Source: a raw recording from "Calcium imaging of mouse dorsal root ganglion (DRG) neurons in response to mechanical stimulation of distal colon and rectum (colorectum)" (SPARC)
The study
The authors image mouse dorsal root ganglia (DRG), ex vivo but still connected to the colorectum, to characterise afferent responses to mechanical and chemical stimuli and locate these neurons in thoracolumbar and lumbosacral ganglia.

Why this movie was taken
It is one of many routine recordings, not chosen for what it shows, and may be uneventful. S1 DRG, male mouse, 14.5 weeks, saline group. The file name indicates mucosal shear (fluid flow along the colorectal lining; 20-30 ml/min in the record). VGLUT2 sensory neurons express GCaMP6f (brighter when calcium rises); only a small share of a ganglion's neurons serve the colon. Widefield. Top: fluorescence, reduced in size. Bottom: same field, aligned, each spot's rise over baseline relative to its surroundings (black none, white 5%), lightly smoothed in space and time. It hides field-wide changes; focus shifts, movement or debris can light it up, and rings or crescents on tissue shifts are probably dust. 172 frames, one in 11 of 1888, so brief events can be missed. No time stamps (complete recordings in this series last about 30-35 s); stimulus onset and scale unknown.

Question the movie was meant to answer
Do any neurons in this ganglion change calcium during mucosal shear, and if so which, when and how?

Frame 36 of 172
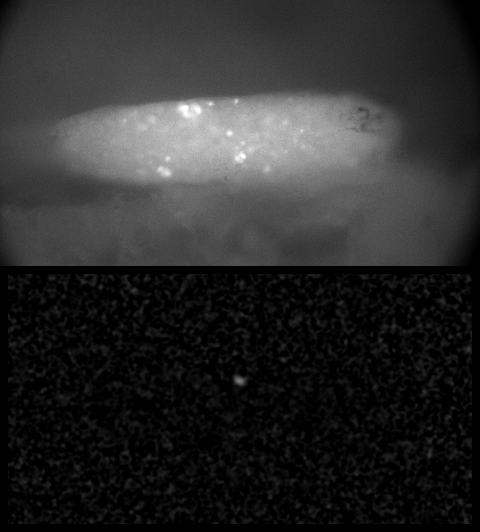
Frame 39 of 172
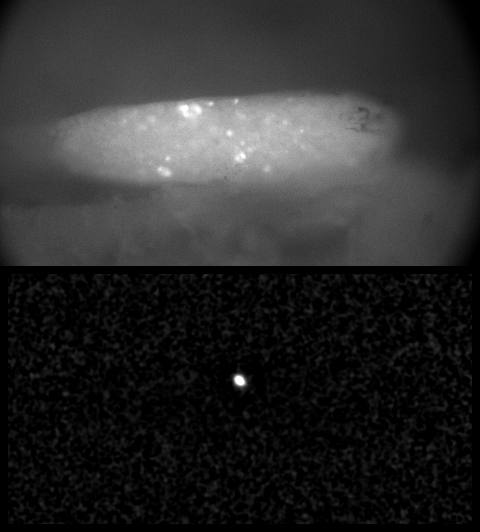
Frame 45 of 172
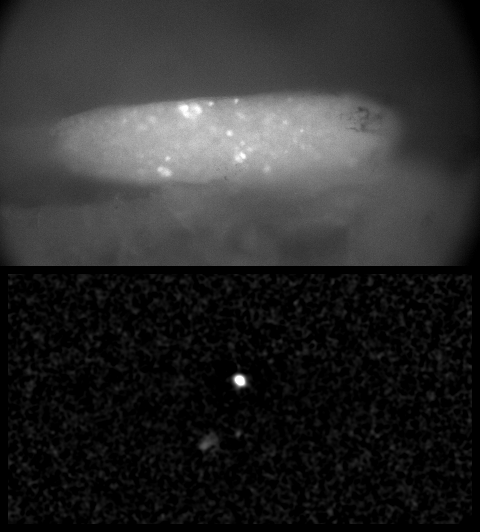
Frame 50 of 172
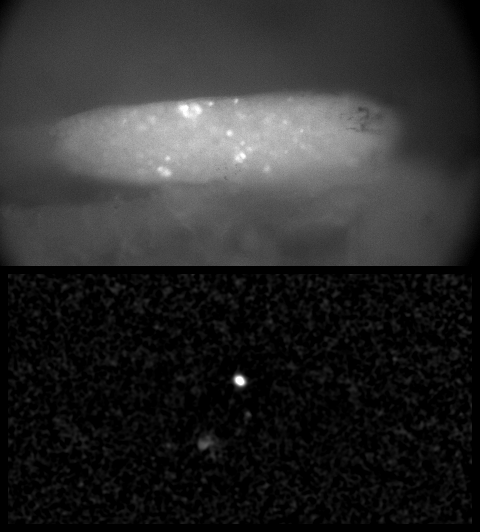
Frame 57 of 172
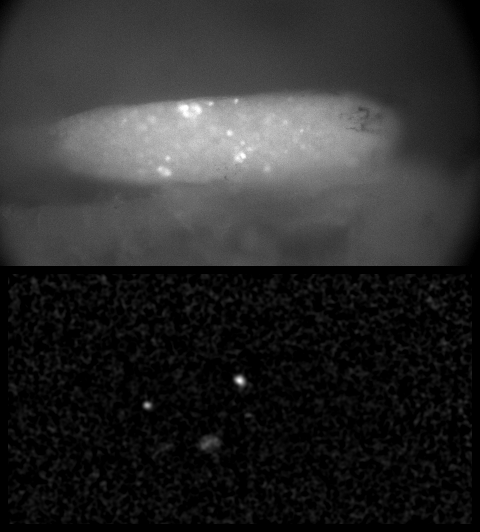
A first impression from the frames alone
Dominant firing passes from one neuron to the next. The frames show one neuron at a time carrying most of the calcium signal: the first (about 39-54), the third (64-88), the fifth (93-103), then the fourth (103-108). Each takes over as the previous one falls; by 93 the third has collapsed while the fifth is near the ceiling. The notes describe staggered onsets but not this repeated exchange. A flow front, fluid bolus or gut contraction crossing separate receptive fields in turn would produce it; adaptation at different rates or chance could too. The order in soma space is not a simple wave, which is expected if position in the ganglion does not map directly onto the gut. The moving-stimulus reading is inference, and the different order in lyr2_2 weakens any fixed sequence.

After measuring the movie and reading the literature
Gut sensory neurons fire staggered, overlapping bursts
In one recording of fluid flow through a mouse colon the brightest sensory neuron changed three times, but the bursts overlapped, the exchanges were no tidier than chance, and neither of two repeat recordings showed the same relay.

Tests that would decide the cause, filming the gut and mapping receptive fields, cannot be run here; those that could be run came out against a tidy relay.

Fluid flow is accompanied by real, local fluorescence rises in all four named neurons, and the first reader saw the brightest one correctly. In unclipped traces the leader is n1 (31-61), n3 (62-91), n5 (92-104), then n4 (105-110). Both panels agree and movement is at most a quarter pixel.

The claim that one neuron at a time carries most of the signal holds in 37 of 79 frames, chiefly while n1 and then n3 lead, but in only 4 of 37 from frame 78 on. By then n3, n4, n5 and an omitted sixth cell burst together. Only one of three exchanges is tight; n4 was above half its maximum before n5 began. Scaling each cell to its own maximum brings the sixth cell in repeatedly and changes the sequence. The 5% display ceiling sharpens the look of exchange but did not create the leader order.

Sliding each trace independently in time gives equal exclusivity (p=0.44) and equal exchange timing (p=0.33). These two tests do detect the real pulses when rearranged to be most exclusive (p=0.001 and 0.016); the correlation test does not, so I give it no weight. The lag test also missed one synthetic tiling of three. Four cells leave little power.

Two further shear recordings of this ganglion show some of the same cells. In lyr2_2 onsets keep the n3, n5, n4 sequence, which favours some fixed order, but within six frames and with cells staying on together; peak order agrees with the main movie in 3 of 6 pairs. In lyr3_3 onset order agrees in 0 of 3 pairs, and n3 fires only after the tissue has returned. Focal layer also differed. lyr3_3 leans towards exclusivity (p=0.13), not beyond chance. A flow front should cross a colorectum in about a second (inference from an assumed lumen width), not hold each leader for seconds.

The best account is ordinary: afferents answer a shared flow episode with individual, trial-varying onset, bursting and decay. This is inference. A slow gut contraction stays possible at about one in eight; the 2021 Krebs recipe lists no nifedipine, unlike the 2019 one. Transient size also varies between neurons for equal activity, so brightness does not rank firing.

The nearest paper, PMC7991386, reports shear-evoked transients in individual neurons and by caption plots them in Figure 6; I found no ordering analysis in the text read. What is left is that relative timing was not reproducible across three recordings of one ganglion in one mouse.

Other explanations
1. Flow front or bolus crossing separate receptive fields: about 0.03. Against: at 20-30 ml/min in a lumen a few mm wide, fluid moves a few cm/s and crosses in about 1 s, about 5 frames (calculation with assumed lumen size); leaders here change after about 31, 30 and 13 frames. For: lyr2_2 onsets do fall within 6 frames in the order n3, n5, n4; against again, lyr3_3 starts with n5 and has n3 last.
2. Slow gut contraction or shape change, differing by trial: about 0.12. For: seconds-long timescale; the 2021 Krebs recipe lists no nifedipine, the 2019 one does; late n3 firing. Against: pair overlaps of 21-63 frames among n3-n6, exclusivity at chance. Decisive test, gut filming, cannot be run.
3. Different adaptation rates to a steady stimulus: contained in the best explanation; does not alone give late onsets or changed order.
4. Inhibition between somata: about 0.01; lyr2_2 correlations are positive (mean r 0.47).
5. Motion, focus or clipping: about 0.03 for the transients themselves. Motion residue could contribute to n3's slow 2% foot; clipping sharpens the apparent exchange.
Remaining probability: mixed or unidentified causes.

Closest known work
Nearest, PMC7991386 (opened): same preparation and stimulus, individual shear-evoked traces (Fig 6 by caption). Differs: no between-cell order analysis found. Left as new: only that relative timing varied across three shear recordings of one ganglion, a small point.
PMC6513768 (opened in part): same laboratory, L5-S1 DRG shear and distension; no relay in the passages read; warns amplitude is not comparable between neurons.
PMC10501318 (keywords only): in vivo sacral DRG imaging with a brush in the colon and balloon inflation; different question.
PMC3791392 (keywords only): calcium imaging of spinal afferent endings in mouse colon under stretch; no shear.
PMC8355373 (not opened, abstract opening only): propagating colonic propulsion, a lead for the slow-contraction rival.

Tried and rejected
Display-only effect as the whole explanation: rejected, unclipped traces keep the leader order. Duplicate frames and drift: none that matter. Mutual exclusion beyond chance: not found at three ROI sizes and three windows, nor over the whole recording. Same order as the main movie in repeats: partly kept in lyr2_2 onsets, lost in its peaks and in lyr3_3. My first draft said the order was absent from both repeats; corrected after counting pairs. Distension responses as a receptive-field test: uninformative, the whole colorectum is loaded. Literature searches returned no title or opening describing such a relay. Not possible here: full-rate traces (one frame in 11 kept), gut filming, receptive-field mapping.

